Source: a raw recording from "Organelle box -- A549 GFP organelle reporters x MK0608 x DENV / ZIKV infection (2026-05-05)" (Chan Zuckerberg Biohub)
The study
Live A549 human lung adenocarcinoma cells, each well with one GFP organelle marker and one mCherry virus reporter, are imaged with or without dengue or Zika virus, and with the antiviral MK-0608 or its solvent DMSO.

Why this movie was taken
It is one of many fields in a systematic collection, not chosen for what it shows. This well received Zika virus and DMSO; dose not given. Other wells with this marker are uninfected, with DMSO or MK-0608. Top left: GFP-TOMM20 (mitochondrial outer membrane). Top right: label-free phase, one plane. Bottom left: mCherry pAL17, a Zika translocation sensor; from general knowledge, such sensors are anchored in the endoplasmic reticulum and designed to enter the nucleus when cut by the viral protease. Bottom right: merge, GFP green, mCherry magenta. Spinning-disk confocal, 0.353 µm per pixel. Four frames, at 0, 6, 12 and 18 h after the first; filming began a few hours after virus addition. GFP is a maximum projection that may not span the cells' depth. Gamma 0.7, fixed contrast; bright parts can saturate. No bleaching, drift or focus correction. Cells can move, divide or detach unseen between frames.

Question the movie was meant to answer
Do the sensor's distribution, the mitochondria or the cells' appearance change over 18 h, and if so, when and in which cells?

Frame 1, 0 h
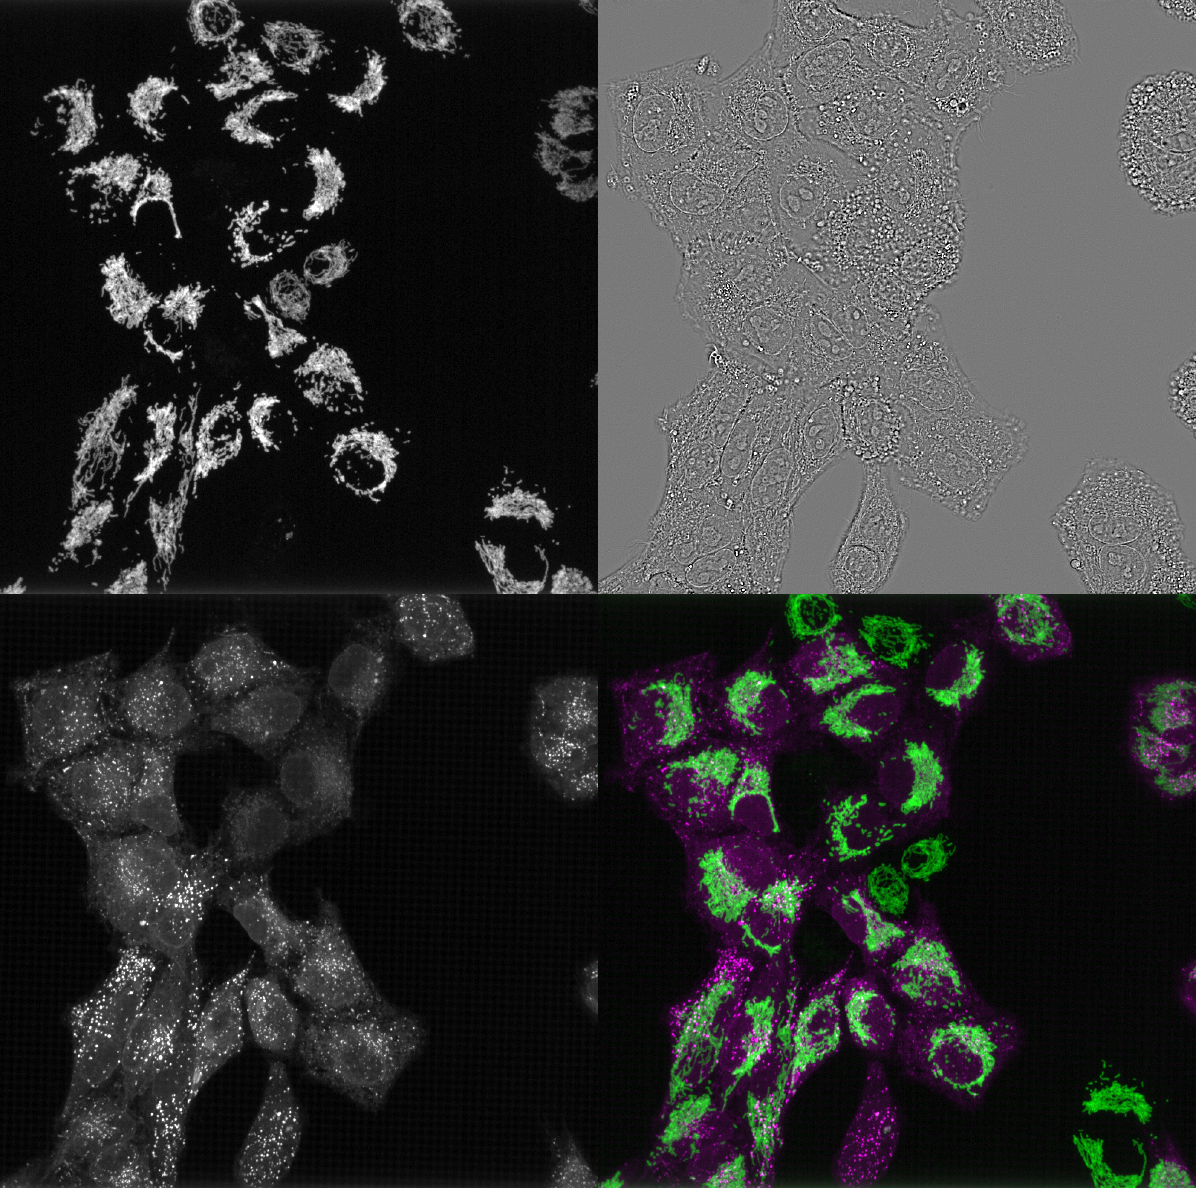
These A549 cells form a spread epithelial island with a few separate neighbours, and the experiment asks how Zika replication alters them. In other work, Zika enters by endocytosis, translates its polyprotein at the endoplasmic reticulum (ER) and remodels that membrane for replication; its NS2B-NS3 protease should cut the sensor and free mCherry to enter the nucleus. TOMM20 marks mitochondria, which supply ATP and host the MAVS antiviral signalling that flaviviruses are known to disturb. DMSO leaves replication unblocked.

The cells now look largely healthy: they are flat and attached, with clear nuclei and nucleoli in phase. Some near the island's right edge are crowded with granules or vesicles, but uninfected islands carry these too. Most cells keep dense mitochondrial networks gathered beside the nucleus; elongated cells at the lower end stretch them into long filaments, while one central cell has short, separate fragments.

Sensor expression is mosaic, and several TOMM20-positive cells lack it, so they cannot report infection. Many expressing cells hold bright puncta over a diffuse signal, possibly sensor aggregates or lysosomal mCherry; uninfected cells show the same pattern, so neither feature signals infection. In the dimmer cells on the island's right side, the nucleus is no brighter than the cytoplasm beside it, so there is no evidence yet of cleavage. Later change within the same cells therefore matters most.

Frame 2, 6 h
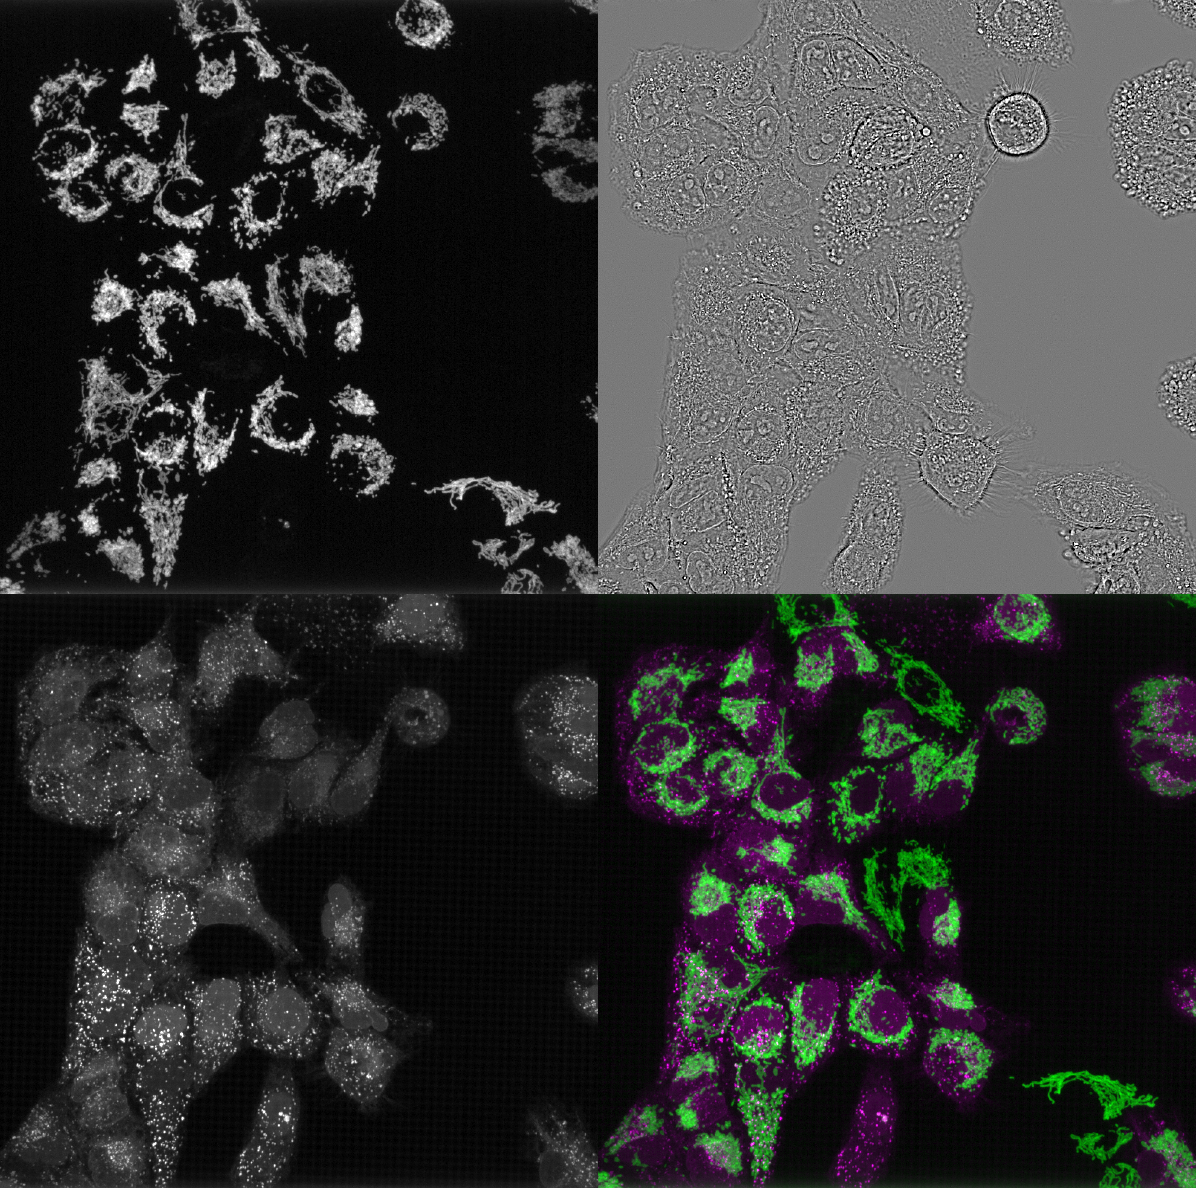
Some sensor-expressing cells may now be cleaving the reporter, which would mean that Zika protease is being made on their ER. Two neighbours in the lower centre of the island and a small cell at its right edge show a smooth sensor signal over the nucleus, filling the space their mitochondria enclose or border. Most other expressing cells remain punctate. Patchy timing would fit unequal infection, but cell thickness or basal leakage could still contribute, and six hours of movement make it uncertain which cells these were at the start.

The island keeps remodelling. One cell beside its upper right edge is now a sphere held by retraction fibres, with mitochondria around a dark centre; this is probably mitosis, though early injury can also round cells. Another at the lower right edge has partly rounded. Mitochondria show no shared collapse: a sensor-negative cell at the lower right has long filaments along its stretched body, while others have short fragments. So widespread cytopathic damage is not evident.

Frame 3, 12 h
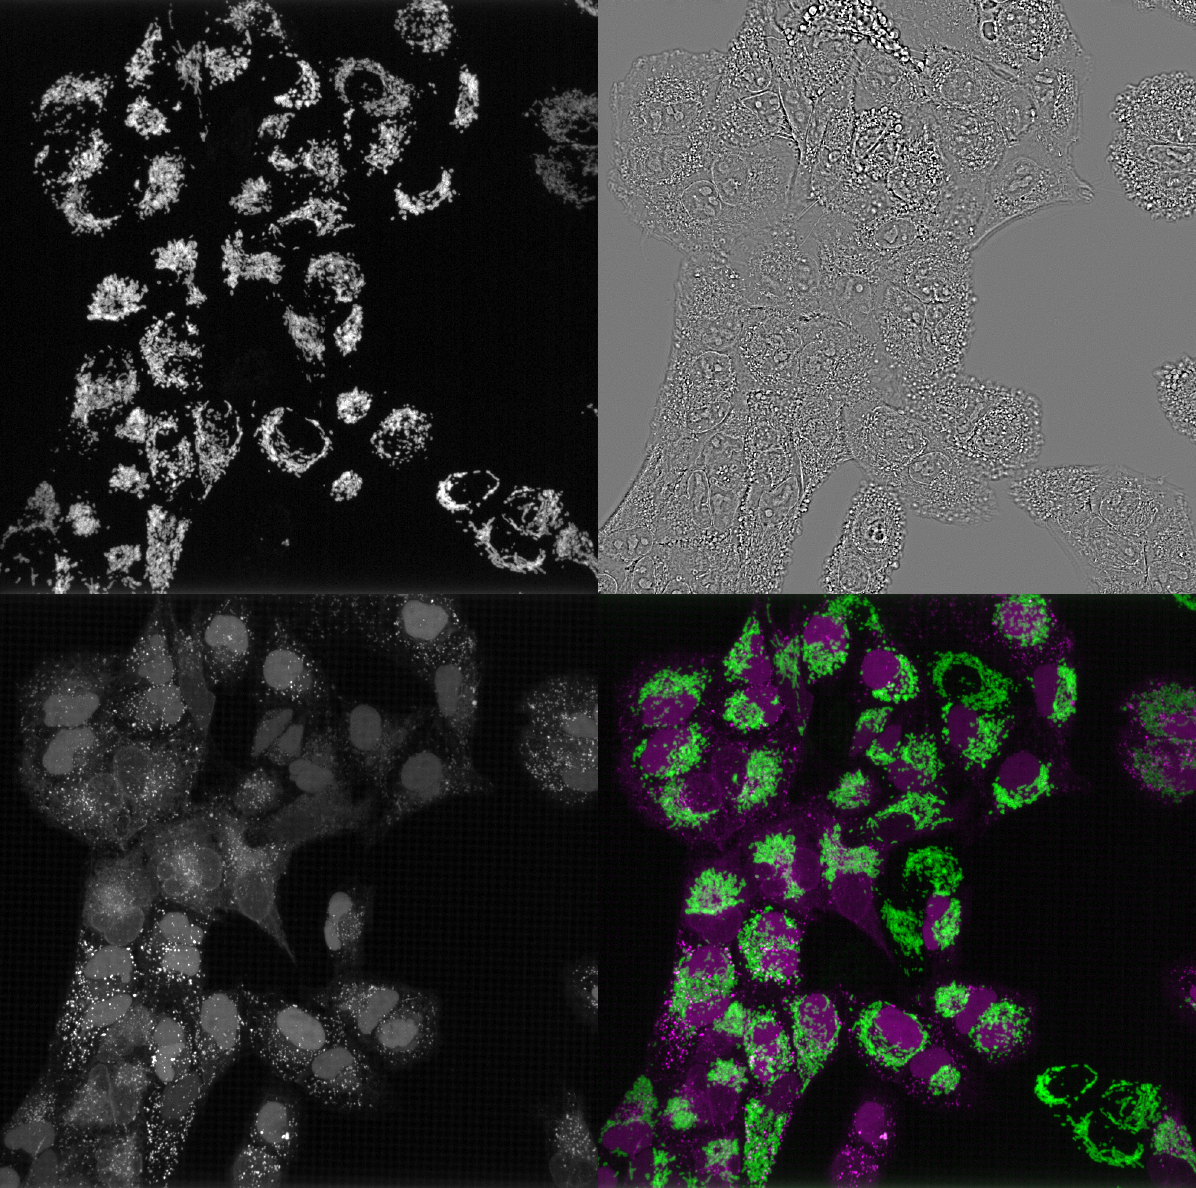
Zika protease is now probably active across much of the island. Many sensor-expressing cells hold mCherry in sharply bounded nuclei above a dimmer cytoplasm, as expected if cleavage frees it from the ER; uninfected cells show no such filling at the same time. Cell thickness no longer explains this well, and the two lower-centre cells suspected at 6 h now seem early members of a wider wave. Timing remains uneven: several mid-island cells keep a mainly cytoplasmic signal, and puncta persist beside filled nuclei, so those puncta need not be uncut sensor. Several nuclei are already notched or lobed, including some in mid-island cells that have not yet filled, so nuclear filling does not cause the shape.

Mitochondria have shortened in many cells; the filamentous network at the left edge is now mostly short pieces. Uninfected cells keep their networks over the same hours, so infection is probably tipping the fission-fusion balance, though local stress could add to it. The sensor-negative cells at lower right, whose filaments now curve around nuclei, cannot report infection.

The sphere has been replaced by flat, attached cells with sensor-filled nuclei, favouring mitosis over death. Coarse vesicles now crowd a cell at the island's top, possibly early injury, but there is no mass detachment.

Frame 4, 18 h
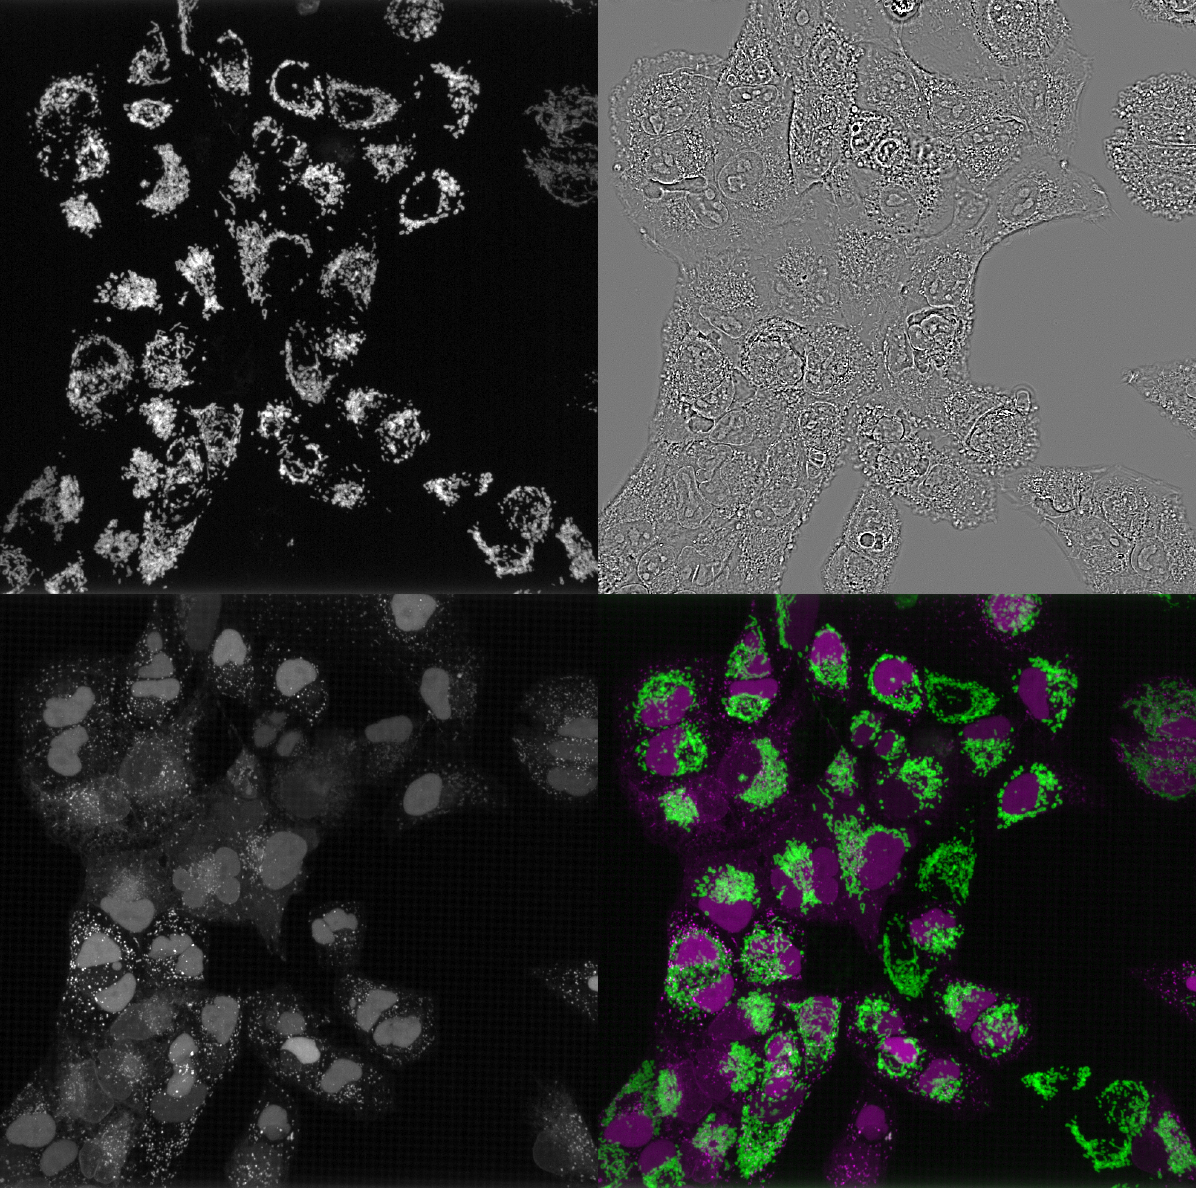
Zika protease probably keeps acting, as cleaved sensor now reaches cells that lagged: the large mid-island cells, mainly cytoplasmic at 12 h, now hold mCherry in their nuclei. A few cells still show diffuse cytoplasmic signal, so infection or cleavage remains uneven.

Many sensor-filled nuclei are notched or kidney-shaped, as several already were at 12 h, often with mitochondria packed into the hollow. In A549 cells, Zika replication vesicles cluster on one side of the nucleus within a microtubule cage (PMC13288479); pressure from such a compartment could dent it, but some uninfected nuclei are lobed too and the ER is unlabelled here.

Across the island mitochondria stay short rather than shortening much more, and some mid-island cells keep filaments. The change is local: at lower centre, long curved filaments have given way to short pieces around a nucleus that is smaller and brighter than at 12 h, probably condensing, although division is not excluded. Sensor-negative lower-right cells shorten now too; they met the same virus, so they may be infected.

Injury is clearer in a few cells. Near the upper right, a compact pair that held two nuclei at 12 h now contains smaller nuclear bodies among coarse vacuoles. The vesicle-crowded top cell is gone, and a rounded body with diffuse TOMM20 at the top margin may be its remains. Most of the island stays attached.

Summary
Zika makes its protease at the ER, where that enzyme should cut the anchored sensor and free mCherry to enter the nucleus. TOMM20 shows how mitochondria fare meanwhile. At 0 h, A549 cells form a flat, attached island with mostly punctate or diffuse cytoplasmic sensor and dense mitochondria beside nuclei. By 6 h, a few cells, notably two in the lower centre, show smooth nuclear signal, probably early cleavage. One cell has rounded on retraction fibres; by 12 h, flat cells with sensor-filled nuclei occupy that area, which favours mitosis over death. Also by 12 h, many nuclei across the island are sharply filled, several are already notched around mitochondria, and mitochondria are shorter in many cells. By 18 h, mid-island cells that lagged have filled nuclei; mitochondria mostly stay short, with further breakup in some cells and networks surviving in others. A few cells look injured, but most stay attached. Infection probably drives the sensor response, because uninfected cells never show it, and probably much of the mitochondrial change.

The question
The movie and its uninfected companions answer this in large part. Sensor redistribution is clear: mainly cytoplasmic at 0 h, nuclear in a few cells at 6 h, in many at 12 h and in most expressing cells by 18 h, with the mid-island cells late. Another field of this well does the same, while the uninfected DMSO and MK-0608 fields examined keep a cytoplasmic and punctate sensor for 18 h. Mitochondria across the island shorten mainly by 12 h, and in the sensor-negative lower-right cells by 18 h; uninfected cells keep networks. Zika also fragments mitochondria in neural cells (PMC7785723). Sensor-negative cells met the virus too, so they are not uninfected controls. Phase shows a vesicle-crowded top cell at 12 h, and at 18 h a vacuolated pair with small nuclear bodies and a rounded body at the top margin, without mass detachment; granular edge cells also occur uninfected. Six-hour gaps blur cell identity and exact onset. Only one well per condition was compared, and because the MK-0608 wells are uninfected, dependence on viral replication is untested here.

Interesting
1. Many sensor-filled nuclei are kidney-shaped or lobed by 18 h, several already at 12 h, with mitochondria in the hollow. A perinuclear replication compartment could be pressing on them. The shape is clear; the cause is a guess, since some uninfected nuclei are lobed and some mid-island nuclei were lobed before they filled. Staining for double-stranded RNA, ER, vimentin and lamin, and scoring uninfected nuclei, would test it.

2. Large mid-island cells respond late. They could have been infected by spread from neighbours, received less virus or resisted it through interferon; the delay is fairly sure, its cause unknown. Denser time sampling with virus-neutralising antibody added after entry, or a JAK inhibitor, would separate these.

3. Bright sensor puncta thin out while nuclei brighten, but this is probably not release of sensor into the nucleus: the share of cell area they occupy about halves here (5.9% to 2.9%) and falls as much in uninfected DMSO fields, where no nucleus fills. Bleaching, focus or normal turnover could explain it. A lysosome marker and a protease-resistant sensor would distinguish these.

